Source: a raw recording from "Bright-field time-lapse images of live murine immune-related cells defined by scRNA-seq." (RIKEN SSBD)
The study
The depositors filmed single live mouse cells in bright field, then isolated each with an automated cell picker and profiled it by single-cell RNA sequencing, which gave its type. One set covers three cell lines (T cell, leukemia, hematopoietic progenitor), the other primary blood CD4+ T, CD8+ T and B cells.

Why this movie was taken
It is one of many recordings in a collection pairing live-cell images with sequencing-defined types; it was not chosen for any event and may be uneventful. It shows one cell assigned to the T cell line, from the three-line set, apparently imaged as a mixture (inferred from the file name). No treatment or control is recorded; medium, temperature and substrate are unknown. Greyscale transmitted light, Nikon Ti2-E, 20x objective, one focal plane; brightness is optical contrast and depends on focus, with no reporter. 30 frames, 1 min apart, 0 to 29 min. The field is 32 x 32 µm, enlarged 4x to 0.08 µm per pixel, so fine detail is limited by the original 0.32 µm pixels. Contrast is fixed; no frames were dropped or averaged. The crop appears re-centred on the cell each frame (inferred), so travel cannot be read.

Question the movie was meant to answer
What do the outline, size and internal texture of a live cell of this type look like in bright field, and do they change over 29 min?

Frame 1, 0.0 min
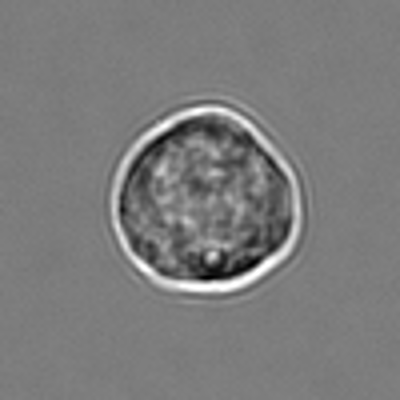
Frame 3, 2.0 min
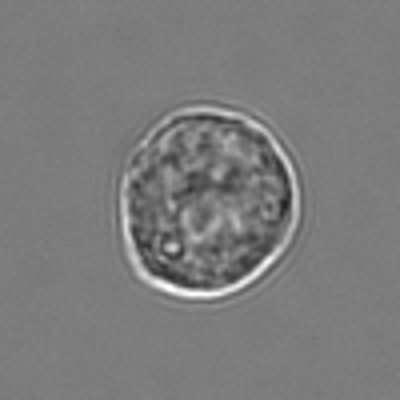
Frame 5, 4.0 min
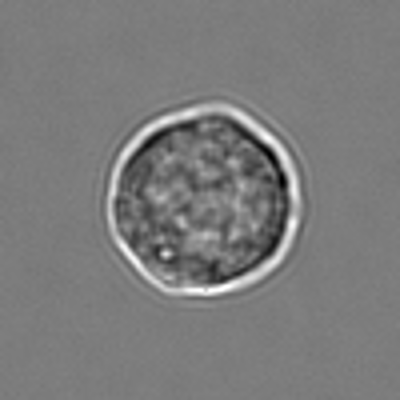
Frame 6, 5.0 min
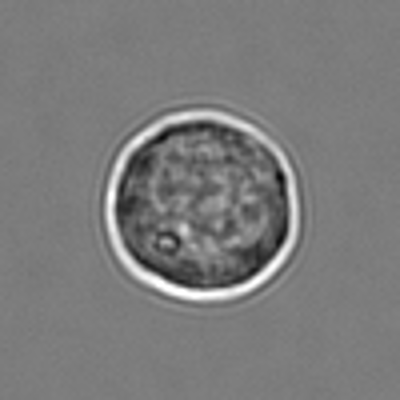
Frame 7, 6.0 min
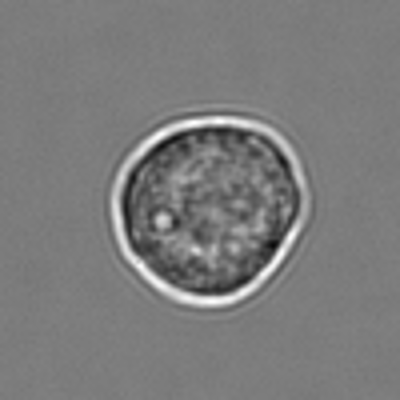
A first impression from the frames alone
Body motion and height changes may be mostly passive tumbling of a loosely held cell. Seen: by my rough readings from the contact sheets, the body's angle about the cell centre changes by about 18 degrees per minute (root mean square) over the movie, and it is broad when 3.5-4.5 µm from the centre but compact at 5-6 µm. Established: Stokes-Einstein-Debye rotation of a free sphere about 15 µm wide in a water-like medium gives roughly 12 degrees per minute about each axis, and more in projected angle for a body off the equator. Inference: the average motion is close to thermal rotation, and one tumbling cell could supply both the angular steps and the height changes. The notes tested mainly in-plane rotation. A tilt about the line joining the centre to the body moves an out-of-focus body sideways with little in-plane turn of the texture. The 'local' step at 10-11 min ends with the body as a broad ring, as a tilt would predict. Steps of 35-40 degrees are the ones most likely to need something more.

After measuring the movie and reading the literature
Round T cell turns; its body partly follows
In one loosely held, round mouse T-line cell, the cell interior turns from minute to minute and an internal body turns with it, to within 10 degrees, in 10 of the 15 one-minute steps that could be measured; the movie cannot show whether heat alone drives the turning, or that the cell also tilts.

The cause was not tested: no fixed or inhibited cells exist in the record, tilt had no direct support, and the cube law could not be tested. What follows concerns one T-line cell.

The cell is round, about 14.7 um across, with one refractile body near its edge. The first reader proposed that the body's wandering and focus changes come from passive tumbling. The measurements behind this hold. The body's angle changes by 20 degrees per minute rms (23 steps), whichever centre is used. While bright, in 18 of 26 located frames, it is a broad ring nearer the centre and compact nearer the edge (rho -0.745). In its 8 dark frames the relation is absent.

Does the interior turn? With the body masked, core texture turns in step with it: r=0.73 over all 23 steps, unselected, permutation p=0.0001; 10 of the 15 significantly matched steps agree within 10 degrees. Two large steps, 8 and 13, agree within 4 degrees. They matter: without them r=0.51, p=0.08. Two-frame turns add up in 18 of 28 cases, against 6 when shuffled.

Other results limit this. Three of the 15 steps disagree by more than 15 degrees despite good texture matches. Four of nine large body steps have no significant match. Over all 23 steps, subtracting the texture turn barely lowers the scatter (18.9 against 20.0 degrees), because poor matches add noise. Longer-lag comparisons often miss the body. At frames 20-22 the body flips dark, bright, dark while texture turns 0 and 8 degrees; tilt, focus drift and local motion remain possible. The outline changes 0.34 um rms each minute and does not turn with the texture. So turning of the interior is seen; turning of the whole cell is inferred.

Heat? Bulk theory gives 12-16 degrees per minute per axis, a similar size, but a nearby wall slows rotation, and medium and temperature are unrecorded. One progenitor cell is a positive control: outline and texture turn together (0.17 to 0.53), closing in 23 of 28 cases against 3 shuffled. It turns 32 degrees per minute in its matched steps, above bulk thermal (p 0.006 or less). One cell cannot separate flow from activity.

A single plane exaggerates the angle of an off-equator body and recentering hides rolling; neither gives the texture agreement. The nearest paper opened, PMC6706139, shows Jurkat cells floating unless held, so movement of unheld cells is ordinary. What is added is a measured interior turn with a co-turning body in one cell, and a caution: granule motion in recentred movies partly reports orientation.

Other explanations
1. Local movement of the body through still cytoplasm as the main cause: about 15%. For: 3 of 15 steps disagree by >15 deg. Against: body and texture steps correlate over all 23.

2. Active, shape-driven or flow-driven turning rather than heat: about 50%, overlapping the main explanation. For: constant reshaping; 1 progenitor cell turns 32 deg/min rms in 24 of 29 matched steps against 15.9-23.5 bulk thermal, chi-square p=6e-7 to 0.006. A wall slows thermal turning further (established). Against: one cell; flow, medium and temperature unknown; no activity test.

3. Nucleus or interior turning inside a non-turning cell surface: about 20%. For: the outline does not turn with the texture in this cell, and the core matches best. Against: the peripheral annulus turned -33 with the core -39 in step 8; 1 clear case.

4. Different bodies before and after frames 18-19: about 20% for identity alone. The body is missing for 2 frames and returns with opposite contrast. The pre-gap relation stands by itself (n=9, r=0.82, p=0.006).

5. Focus drift as main source of the height changes: about 15%. Rim halo does not track ring width (rho -0.05, a check, run with the mis-seeded frame 2), but a shift of about 1 um could flip contrast at 20-22.

6. Projection and processing artefact: about 5% for the co-rotation. One focal plane magnifies the angle of a body off the equator and hides depth, recentering hides rolling and travel, and 0.32 um pixels were enlarged 4x. Frames were not averaged. Neither the choice of centre nor the pipeline (mirrored and shuffled nulls) gives the correlation.

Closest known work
Nearest opened: PMC6706139 (passages only): live Jurkat cells float freely unless covered by agarose. Same: unheld T-line cells move during imaging. Differs: no rotation measured, no granule tracked. Left as new: a measured minute-scale interior turn with a co-turning body in 1 T-line cell.
PMC11536124 (opened, passages only): suspension cells, K562 and T cells among them, rotated by droplet vortices. Same: round cells turned and viewed from many sides. Differs: driven rotation.
PMC5670181 (not opened; abstract): simulated vesicles turned by active particles. Model only.
PMC2737638 (not opened; abstract): thermal forces drive submicron particles in cells. Translation in cytoplasm, not whole-cell turning.
No paper found in ten searches compares lymphoid-cell rotation with Stokes-Einstein-Debye.

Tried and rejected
Full-interior matching: 17 of 29 steps above null. Sector matching near the body: too noisy (null 0.77). Equatorial shell model: impossible steps at 20-22. Whether free rotation would take the body inside r=3.4 um: uninformative, P=0.13-0.28. Tilt test: rho -0.12, no support. Cube law: T-line matches 6, 4, 6 of 29. Closure with selection: 5 of 6 here, 15 of 15 progenitor; unselected 18 of 28 and 23 of 28, shuffled 6 and 3. Direct longer-lag turns often missed the body: 6 to 8 texture -12 (peak 0.32), body 55; 7 to 9 -27, body -10; 10 to 12 12, body 38; 15 to 17 -36, body -54. A 3.0 um core gave only r=0.43 over 23 steps. The 50 deg tilt needed at step 16 is a hand estimate.

